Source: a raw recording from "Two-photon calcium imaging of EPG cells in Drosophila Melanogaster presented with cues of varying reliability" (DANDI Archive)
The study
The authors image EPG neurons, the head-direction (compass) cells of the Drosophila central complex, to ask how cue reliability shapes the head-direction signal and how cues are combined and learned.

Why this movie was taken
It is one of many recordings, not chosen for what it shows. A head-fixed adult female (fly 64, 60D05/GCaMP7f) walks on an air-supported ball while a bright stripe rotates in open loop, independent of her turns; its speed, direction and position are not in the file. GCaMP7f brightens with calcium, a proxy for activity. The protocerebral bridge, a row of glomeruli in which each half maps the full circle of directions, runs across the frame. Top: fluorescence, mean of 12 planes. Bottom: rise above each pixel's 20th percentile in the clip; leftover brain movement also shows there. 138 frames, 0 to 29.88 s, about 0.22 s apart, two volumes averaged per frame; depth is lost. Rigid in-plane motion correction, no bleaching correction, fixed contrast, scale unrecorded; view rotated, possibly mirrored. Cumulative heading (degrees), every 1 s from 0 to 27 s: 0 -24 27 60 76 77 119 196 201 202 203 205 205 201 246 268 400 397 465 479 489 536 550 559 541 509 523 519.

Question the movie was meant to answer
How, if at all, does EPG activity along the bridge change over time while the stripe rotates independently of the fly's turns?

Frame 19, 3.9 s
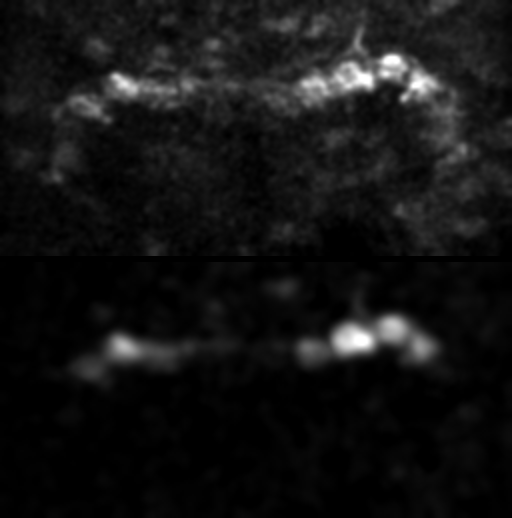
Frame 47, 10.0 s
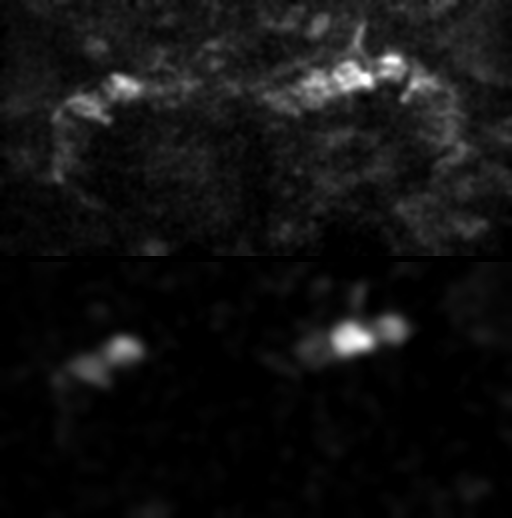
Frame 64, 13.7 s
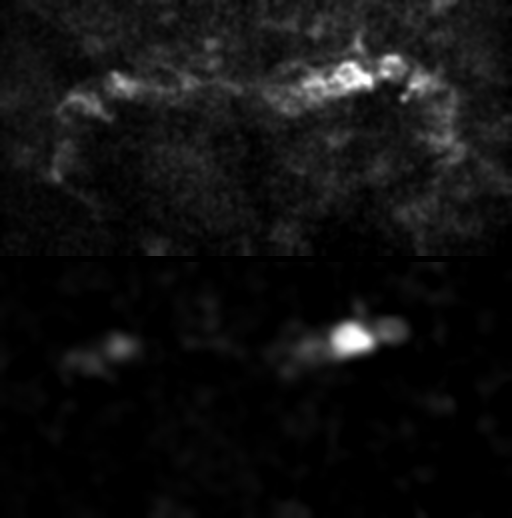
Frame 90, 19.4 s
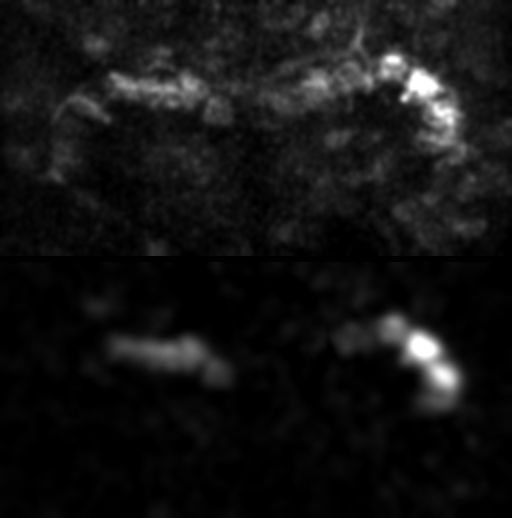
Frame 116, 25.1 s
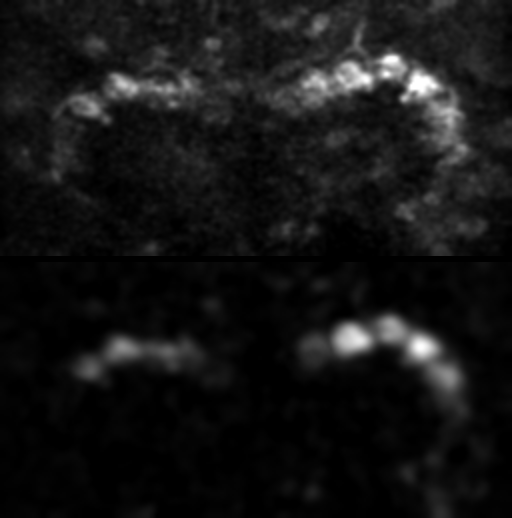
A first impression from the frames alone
The compass switches from swinging back to completing full laps, without losing the 3.8 s beat. Seen: in four cycles (about 3.5-5, 7.6-8.5, 11.1-12.4 and 15-16 s) the bump advances to the bend and falls back to the medial glomeruli. From about 19 s it continues through the lateral limb and wraps past the map's edge, three times running. Third-glomerulus onset stays at about 3.8 s intervals throughout. Established: ring neurons bring visual input to EPG cells, and ring-to-EPG synapses change with experience. Inference: over part of the cycle the visual drive seems ambiguous or absent, so the ring can reach the same next position by either direction. The same stimulus may then give a half-circle oscillation or a full rotation depending on network state or learned weights. A stripe that changed its own motion is an alternative, because its position is missing.

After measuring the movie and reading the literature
Fly compass changes its route around the circle
While a bright stripe circled one fly at what should be a constant speed, its compass signal first swung out and back (three clear cycles of four) and later crossed the edge of its map three times, but strict scoring found no unambiguous complete lap.

The two tests that would settle the cause cannot be run here: the stripe's position is missing, and this fly's other blocks cannot be aligned to stripe angle. What follows is what one fly's movie shows, and how far it goes.

Compass neurons form a bump of activity that a landmark can drag around a ring. A stripe circled the fly regardless of her turns. The first reader saw the bump swing out and back in four cycles, then make full laps three times, with no change of beat.

The beat is real: 3.80 s, or 94.7 deg/s, with both bridge halves in agreement. Clean swings number three of four; the one at 4.4-4.8 s is a split into two spots. Forward wraps past the edge of the map number three of three, at 19.7, 23.7 and 27.4 s, and use lateral glomeruli scarcely active before. Complete laps are another matter. Strict scoring finds none unambiguous in seven cycles. The best candidate, 17-21.4 s, passes through a weak bump. The two later wraps are followed by a near-180 deg step and by a backward move. The late cycles shift the difficult hand-over rather than abolish it.

Motion, focus and bleaching do not explain the change of route. Frame averaging and slow calcium decay could explain one- or two-frame splits, however; only two of six split runs, of three and five frames, last longer than the simulated limit.

The favoured account is that the stripe fixes re-entry but anchors the bump weakly over part of its circle, where ring state decides the route. Early bumps stop at 165-202 deg and turn back; later ones pass the antipode of the re-entry point and go on. A shorter-arc rule fits the unambiguous cycles at one lead, 6 of 6, but 'always forward' fits 5 of 6, and at shorter leads the rule does no better. It helps mainly in another fly's movie, 6 of 6 against 2 of 6. The test is partly circular.

Learning is possible: lateral recruitment rises after a bout of turning, and dopamine paired with a cue strengthens it. But the ordered switch repeats in neither testable movie, and mixed routes are clear in one of two. Turning has no consistent relation to route.

The nearest paper opened, Fisher 2022, already shows incomplete tracking of a rotating bar. Passages read in the source paper do not report this, though Extended Data Fig. 7 uses the protocol and was unavailable. What remains new is modest: one fly's change of route at constant beat.

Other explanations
1. Lasting Hebbian change in the ring-to-EPG map: about 25%. For: cycles 5-8 recruit G6-G7 more (peaks 0.60-1.11 vs 0.17-0.55 in cycles 1-4), after a bout of turning (201 to 465 deg, 13-18 s); dopamine paired with a cue strengthens its influence (PMC9729112). Against: the ordered change repeats in 0 of 2 testable movies. One switch in 30 s cannot separate learning from state.
2. The fly's own turning pushed the bump: about 12%. For: +132 deg at 15-16 s during a fall-back. Against: fall-backs near 8 and 11-12 s came with almost no turning; wraps at 19-20, 23-24 and 26-27 s came with +10, -18 and -4 deg. Bump-step versus heading-step correlations (residual) are +0.32 here, -0.34, -0.04 and -0.37 elsewhere.
3. The stripe changed its motion: about 5%. Against: Methods give a fixed speed per block; measured rates sit 3-5% above nominal 30, 90 and 180 deg/s. Not excluded without a log; recorded clips are 30 s although Methods say 60-s blocks.
4. Imaging or display artefact as the cause of the route change: about 3%. Depth averaging can merge signals but does not explain a coherent change in both halves. Two-volume averaging and indicator decay can explain the 1-2 frame splits.

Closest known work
Nearest opened: PMC9729112 (by keyword), Fisher 2022. Same: EPG imaging with an open-loop bar, incomplete cue tracking attributed to conflict with self-motion, cue-bump information per rotation. Differs: ellipsoid body, bar at about 18 deg/s, no route change or two-spot hand-over in passages read. What is left as new is small: one fly's change of route at constant beat, and two hand-overs lasting 3 and 5 frames.
PMC12321575 (opened by keyword): source paper, same data type and plastic ring-attractor model; no route change in passages read.
PMC11349202 (opened by keyword): spiking model with a constant-velocity bar; no swing-to-lap change in passages read.
PMC5328262 (abstract only): model of remapping of a 270 deg arena.
PMC7753972, PMC8115876, PMC4704792: tried, not in the open collection.

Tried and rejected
Counting laps by unwrapped phase alone: totals differ by a full turn between halves and normalisations because some steps are near 180 deg. My earlier statement that mixed routes occur in 2 of 3 other movies: withdrawn, because strict scoring supports 1 of 2 testable. My earlier reading of 17-21.4 s as a complete lap: reduced, since strict scoring marks it ambiguous. Short split hand-overs as biology: not separable from averaging and decay. Heading as sole driver: inconsistent signs. Wind movie as a heading-sign control: weak, -0.23. Brain motion and bleaching: not supported. Autocorrelation at 1.74 s in rec_15982095: weak, 0.30. Further searches found nothing closer.

